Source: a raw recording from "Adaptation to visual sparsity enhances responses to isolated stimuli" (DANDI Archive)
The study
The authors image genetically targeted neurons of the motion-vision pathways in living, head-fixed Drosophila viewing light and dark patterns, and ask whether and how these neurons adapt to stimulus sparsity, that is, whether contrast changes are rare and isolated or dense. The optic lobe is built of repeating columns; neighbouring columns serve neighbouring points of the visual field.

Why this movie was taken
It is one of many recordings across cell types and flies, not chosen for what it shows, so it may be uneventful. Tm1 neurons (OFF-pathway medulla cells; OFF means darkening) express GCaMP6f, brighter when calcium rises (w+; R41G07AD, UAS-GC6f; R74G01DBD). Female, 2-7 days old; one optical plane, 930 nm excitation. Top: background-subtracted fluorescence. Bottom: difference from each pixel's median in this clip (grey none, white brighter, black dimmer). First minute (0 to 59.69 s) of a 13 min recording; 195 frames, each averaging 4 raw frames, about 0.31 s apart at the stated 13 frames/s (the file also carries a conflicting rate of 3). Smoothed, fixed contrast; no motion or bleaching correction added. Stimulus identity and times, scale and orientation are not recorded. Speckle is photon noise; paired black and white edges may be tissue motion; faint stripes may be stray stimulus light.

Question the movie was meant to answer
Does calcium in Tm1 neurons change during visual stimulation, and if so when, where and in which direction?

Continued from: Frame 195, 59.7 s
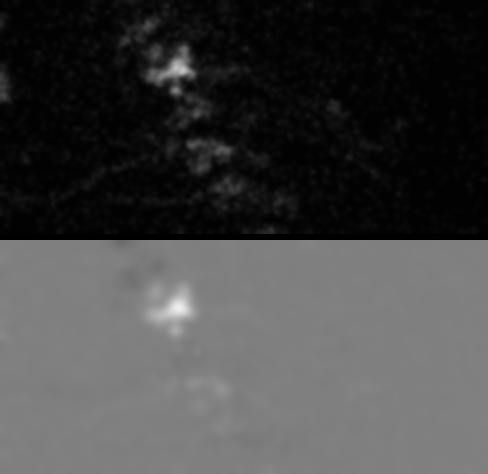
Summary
Tm1 cells tile the visual field, one per column, and carry darkening signals toward T5. In this plane, six or so Tm1 arbors and several probable axons show calcium that rises and clears column by column. Activity comes in two regimes. After irregular early responses, broad rounds recur about every 2 s, seven times from about 4.6 to 18 s, with different columns leading. The rhythm then stops. From 26.8 s four isolated, larger responses sweep along the chain: from first toward sixth column at 26.8–27.7 s, back from the sixth end at 38.5–39.4 s and 46.2–47.4 s, and forward again at 55.1–56.6 s. Each crosses in about 0.6–0.9 s. Averaged over the columns, sweep peaks are about two to four times the rhythmic peaks. Weaker second responses follow at 40.0–41.2, 47.7–48.0 and 57.2–57.8 s, and the third (44.3 and 58.8 s) and second (59.7 s) columns also respond almost alone. Dark features first crowded in time, then rare and moving both ways, would explain this. Tissue shift alters some outlines but cannot easily produce these sequences.

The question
The movie answers this largely. Tm1 calcium clearly changes; the strong changes are increases, located in individual columns and often in their probable axons. Frames at 27.1, 39.4 and 46.8 s show columns unequally active within sweeps. Dips below median are small and could reflect resting calcium or movement, so inhibition is not shown. Stimulus times are not recorded, but in another fly of the study ON-pathway Mi1 cells show seven responses about 2 s apart from 4.6 to 17 s and then single ones at 26.5, 40.3, 46.5 and 56.0 s, close to the timing here. A shared stimulus schedule is therefore likely, and spontaneous activity cannot easily explain the main events. Larger responses to rare events than to crowded ones are what adaptation to stimulus density would produce, but the two regimes may also differ in contrast, size or path, so adaptation is suggested, not shown. The conflicting frame rate makes absolute durations provisional, but not the order of events.

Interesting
1. Sparse sweeps evoke much larger calcium signals than the rhythmic rounds: 4 to 5 times in the first, third and fifth columns, about 2 to 3 times in the second, fourth and sixth. Tm1 gain may fall when contrast changes are dense, or the sweeping features may simply be stronger. Confidence in the difference is high, in the cause low to moderate. Present identical edges alone and embedded in dense changes.

2. Activity crosses the same columns in both directions, which argues against fixed latency differences. A moving stimulus is most likely; in other work retinal muscles also shift fly receptive fields (PMC10103069), so eye movement could contribute. The upper neurite leads in some passes and lags in others, out of step with the third arbor it seems to approach, so it probably belongs to a cell off this line and the features may travel in more than two directions. Confidence in the order is high, in the cause moderate. Align with stimulus records, track the retina, and image a volume.

3. A distant spot lights up with the first column in all four sweeps (26.8–27.1, 39.4, 47.1, 55.4 s) and at 1.2–1.5 s. It is probably a neurite of that cell or a close neighbour. The tissue also moves sideways slightly in several sweeps, so the fly may move when the scene does. Confidence is moderate for the neurite, low for the movement. Record behaviour alongside a calcium-insensitive marker.

